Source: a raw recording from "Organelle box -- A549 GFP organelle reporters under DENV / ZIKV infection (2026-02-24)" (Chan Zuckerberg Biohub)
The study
Live human A549 lung adenocarcinoma cells, each well carrying one GFP-tagged organelle marker, were imaged in 3D every 6 h on a spinning-disk confocal, in dengue-infected, Zika-infected and two uninfected wells. The collection pairs organelle reporters with label-free phase.

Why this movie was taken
It is one of 9 dengue fields with this marker, all from well C3; fields may overlap and are not independent replicates. It was not chosen for what it shows. Left: GFP-tagged VPS35, a retromer/endosome marker, as a maximum projection that may not span the cells' whole depth (reduced in size, gamma 0.7, fixed contrast; the brightest parts can saturate). Right: one plane of label-free phase, reconstructed from brightfield. There are only 4 frames, at 0, 6, 12 and 18 h after the first; filming began a few hours after virus was added, exact delay and dose not given. Scale 0.352 µm per pixel. No channel reports which cells are infected. Cells can move, divide or detach unseen between frames. No correction for bleaching, drift or focus was added.

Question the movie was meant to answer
In a dengue-exposed well, what do the VPS35-GFP signal and the cells' appearance in phase look like over 18 h, and does either change?

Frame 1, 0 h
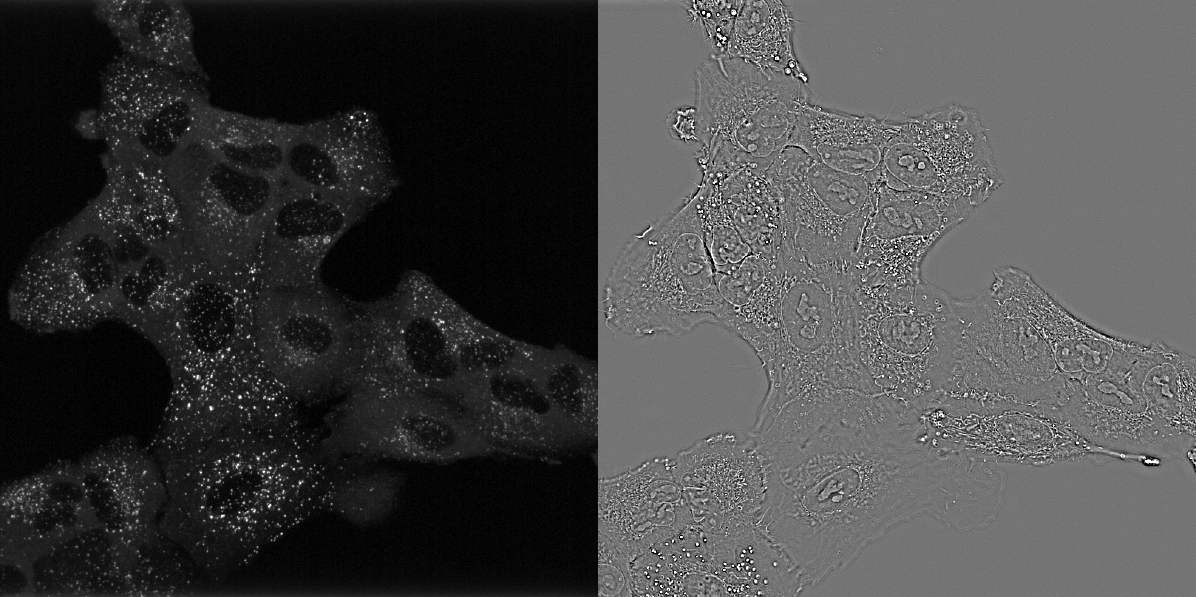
VPS35 is the core subunit of retromer, a coat that cycles between the cytosol and endosomes. In other cells, Rab7 and SNX3 help recruit it to the endosomal membrane, where it sorts receptors away from lysosomal degradation and back to the Golgi or cell surface [PMC6031384]. The GFP signal fits both pools here: a cytosolic haze that is low in the nuclei, and hundreds of small puncta, probably retromer-coated endosomes. Those over the nuclei most likely sit above or below them, flattened into view by the projection.

Dengue virus typically enters by endocytosis, fuses mainly from late endosomes [PMC2592694] and replicates on ER membranes, so the experiment asks whether endosomal sorting or cell health shifts as infection proceeds. Virus was added hours ago, so this is not an uninfected baseline, and nothing identifies infected cells.

The A549 cells now form a spread, mostly attached sheet with open gaps, thin lamellar margins and intact nuclei with clear nucleoli in phase. Endosomes are scattered in some cells and clustered beside the nucleus in others, and their brightness differs between neighbours, perhaps through unequal reporter expression. One cell with dim VPS35 is packed with round bodies about 1 µm across that are optically dense in phase, as nucleoli are, so they are probably lipid droplets rather than watery vacuoles. Another trails a long, thin process. Neither feature is specific to infection.

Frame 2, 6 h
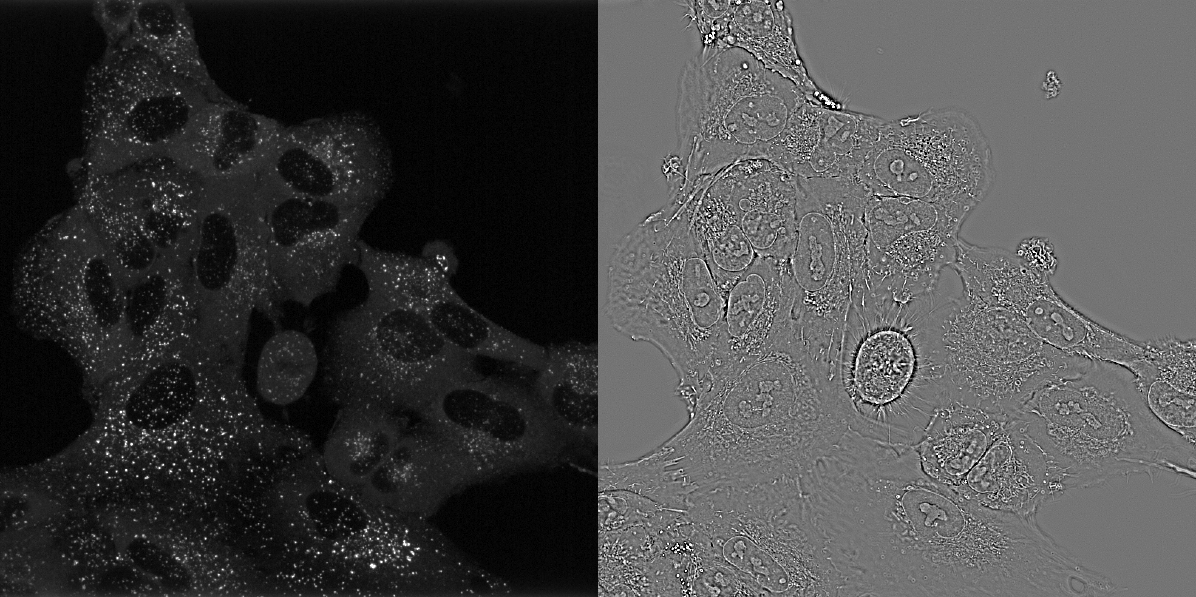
The sheet is still cycling and remodelling: one cell has rounded up for mitosis, held to the substrate by spike-like retraction fibres. Its VPS35-GFP haze now fills the body with no dark nucleus, as expected once the nuclear envelope breaks down and cytosolic protein mixes in. A faint darker centre may be the chromosomes. It is probably the dim, flat cell that occupied this spot at 0 h. Its endosomes persist as small, scattered puncta.

Nearby, two small, closely apposed cells each hold a VPS35 cluster beside an irregular nucleus. They are probably new daughters, perhaps of the cell with the long process, which is gone, but the division itself was not caught.

Elsewhere retromer remains punctate, with bright and dim cells still side by side, so no sheet-wide redistribution is evident, while the cells spread from about 56% to 66% of the field. A smaller group of dense droplets remains near where the droplet-packed cell lay, although the cell's outline can no longer be followed. At one margin a granular, ruffled lobe shares its GFP haze and puncta with the spread cell beside it, so it is more likely a protrusion or bleb of a living cell than a detached dying one.

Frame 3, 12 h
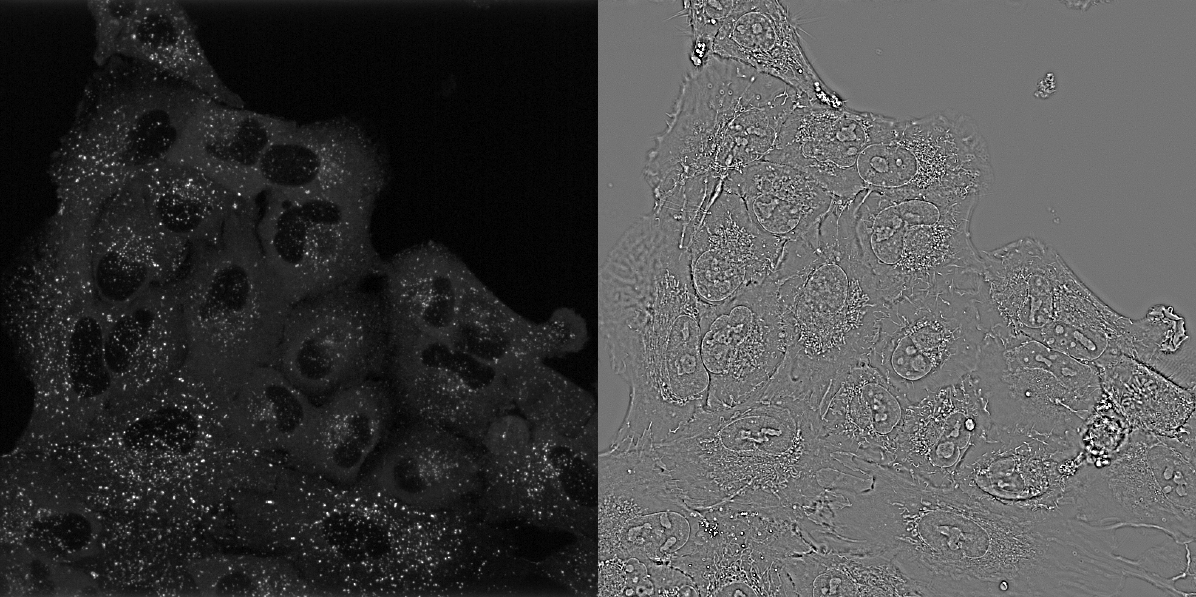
The sheet goes on spreading and closing its gaps, now covering about 74% of the field. The mitotic cell is gone from its place, and flattened cells with dark, well-defined nuclei now lie there, so it probably divided and its daughters re-formed nuclear envelopes that exclude cytosolic VPS35 again. Which cells are its daughters cannot be traced across 6 h.

The two closely apposed cells have probably separated and spread, as cells matching them now lie further apart. Each keeps a VPS35 cluster beside its nucleus, consistent with endosomes gathered near the centrosome by dynein, as in other cells.

One cell's nucleus has become deeply bent around a round pocket of granules and VPS35 endosomes. In what is probably the same cell it was oval at 0 h and only dented on that side at 6 h, so the pocket and nucleus may be reshaping each other. A small separate body that also excludes VPS35 beside it could be a micronucleus.

A granular, refractile round body with diffuse GFP and few puncta has appeared among spread cells, possibly a dying or rounded cell. A ruffled lobe at the free margin joins its cell through a neck, clearly a living protrusion, but it lies some 50 µm from the lobe seen at 6 h and may be a new one.

Retromer remains punctate in bright and dim cells alike, giving no clear sign of loss from endosomes or widespread cell damage.

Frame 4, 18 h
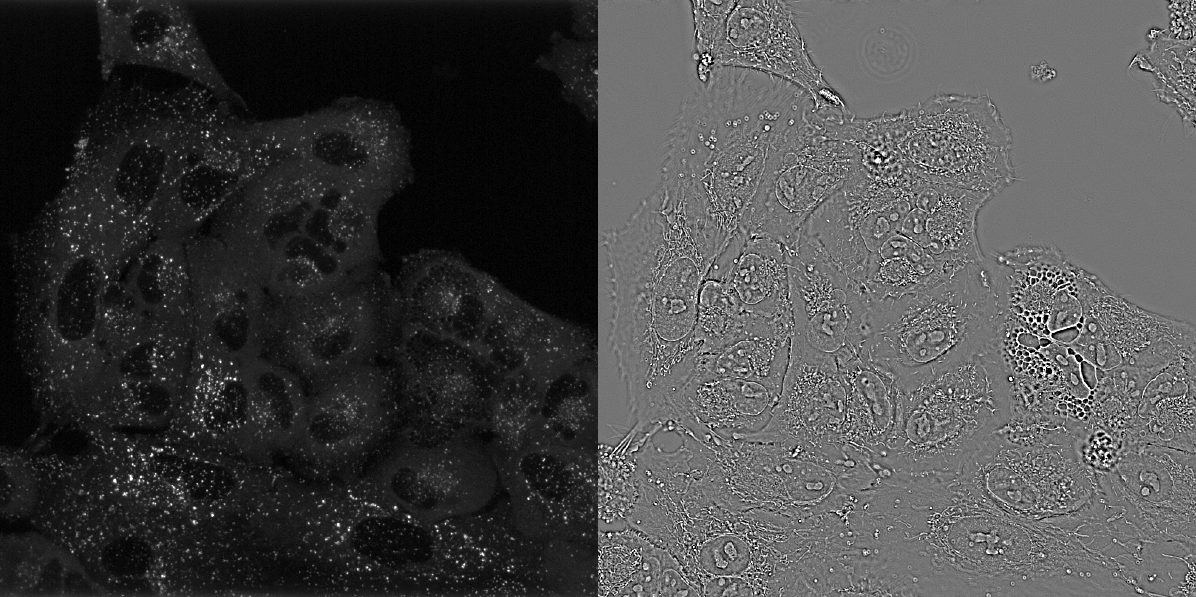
The sheet stays alive, motile and probably dividing, but what look like two abutting cells beside the free edge have filled with vacuoles since 12 h. The bodies, mostly about 1–3 µm across with a few clear compartments near 10 µm, crowd both nuclei and press into a honeycomb. They are less dense in phase than the cytoplasm and show as shallow gaps in the VPS35 haze, so they are probably fluid-filled, unlike the dense droplets at 0 h. VPS35 stays in puncta in the granular areas that the vacuoles surround and makes no bright rings around them, so they are not obviously retromer-coated endosomes. Swollen ER or endolysosomes are possible. Vacuolation has been reported for dengue-exposed monocytes [PMC8121593] and Zika-infected muscle cells [PMC7508361], but without an infection marker it cannot be assigned to dengue here.

Clusters of smaller nuclei now lie where fewer, larger ones were, suggesting divisions between frames. Where the deeply bent nucleus lay, three lobed nuclei with small satellite bodies meet, each facing its own VPS35 pocket, perhaps after a faulty or multipolar division of that cell, or with neighbours crowding in. Another cell holds dense, bright puncta beside its nucleus, no stronger than a cluster seen in a different cell at 6 h.

The marginal lobe has gone, probably retracted. The granular round body persists but has lost its diffuse GFP, favouring a dead cell or remnant. Retromer remains largely punctate, with no sheet-wide shift over 18 h.

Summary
Retromer, built around VPS35, cycles between cytosol and endosomes, where it retrieves receptors from lysosomal degradation. From 0 to 18 h, VPS35-GFP showed both pools: a cytosolic haze excluded from interphase nuclei and many small puncta, probably coated endosomes, scattered or gathered beside nuclei. Bright and dim cells stayed side by side.

Around this stable pattern the A549 sheet kept remodelling and spread from about 56% to 77% of the field. At 6 h one cell was rounded on retraction fibres, and its haze had no dark nucleus, as expected after nuclear envelope breakdown. Two closely apposed cells nearby were probably new daughters. By 12 h spread cells with VPS35-excluding nuclei lay where the mitotic cell had been. A granular round body appeared at 12 h and persisted at 18 h without its diffuse GFP, probably a dead cell or remnant. At 18 h two neighbours near the free edge were packed with vacuoles, and three lobed nuclei lay where one bent nucleus had been. Most cells remained spread and attached.

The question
The movie answers the descriptive question largely. VPS35-GFP remains punctate over a dim haze: detectable puncta fell only from about 74 to 67 per 1000 µm² of cell area and dimmed by about 10%. Two other dengue fields, one Zika field and one of two uninfected fields showed a similar small dimming, so it may be bleaching or cell spreading and is not evidence of a dengue effect. The phase images show a living sheet with a few abnormal cells, most clearly the vacuolated pair, so visible change is local rather than general. Saturation and projection depth could still hide subtle shifts. With no infection marker, no pre-infection frame, few control fields and 6 h gaps, the movie cannot attribute stability or change to dengue.

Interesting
1. Two neighbouring cells fill with honeycomb-like vacuoles between 12 and 18 h, without bright VPS35 rings. These are less dense than cytoplasm in phase, opposite to the dense droplets at 0 h, so they are probably watery vacuoles rather than lipid droplets. No comparable honeycomb appeared in two uninfected, one Zika and two other dengue fields, but one site is too few to link it to infection. Vacuolation is clear, its origin unknown. Test with LAMP1 and ER markers plus dengue NS3 or dsRNA staining, against uninfected wells.

2. A nucleus that is oval at 0 h appears dented at 6 h and deeply bent at 12 h around a VPS35-rich pocket, with a small satellite body. At 18 h three lobed nuclei with satellites, each with its own pocket, lie there. Multipolar or faulty mitosis, nuclear fragmentation or overlapping neighbours could explain this. Confidence is moderate for the bending, low for the cause. Test with histone, lamin and centrosome reporters imaged every few minutes.

3. Dense perinuclear VPS35 clusters come and go: different cells hold one at 6 h and 18 h. Equally strong or stronger clusters occur in uninfected wells, so they are probably ordinary endosome gathering, perhaps by dynein, or local cell thickness. Test with 3D stacks, EEA1, Rab7 and centrosome markers, and dynein inhibition.

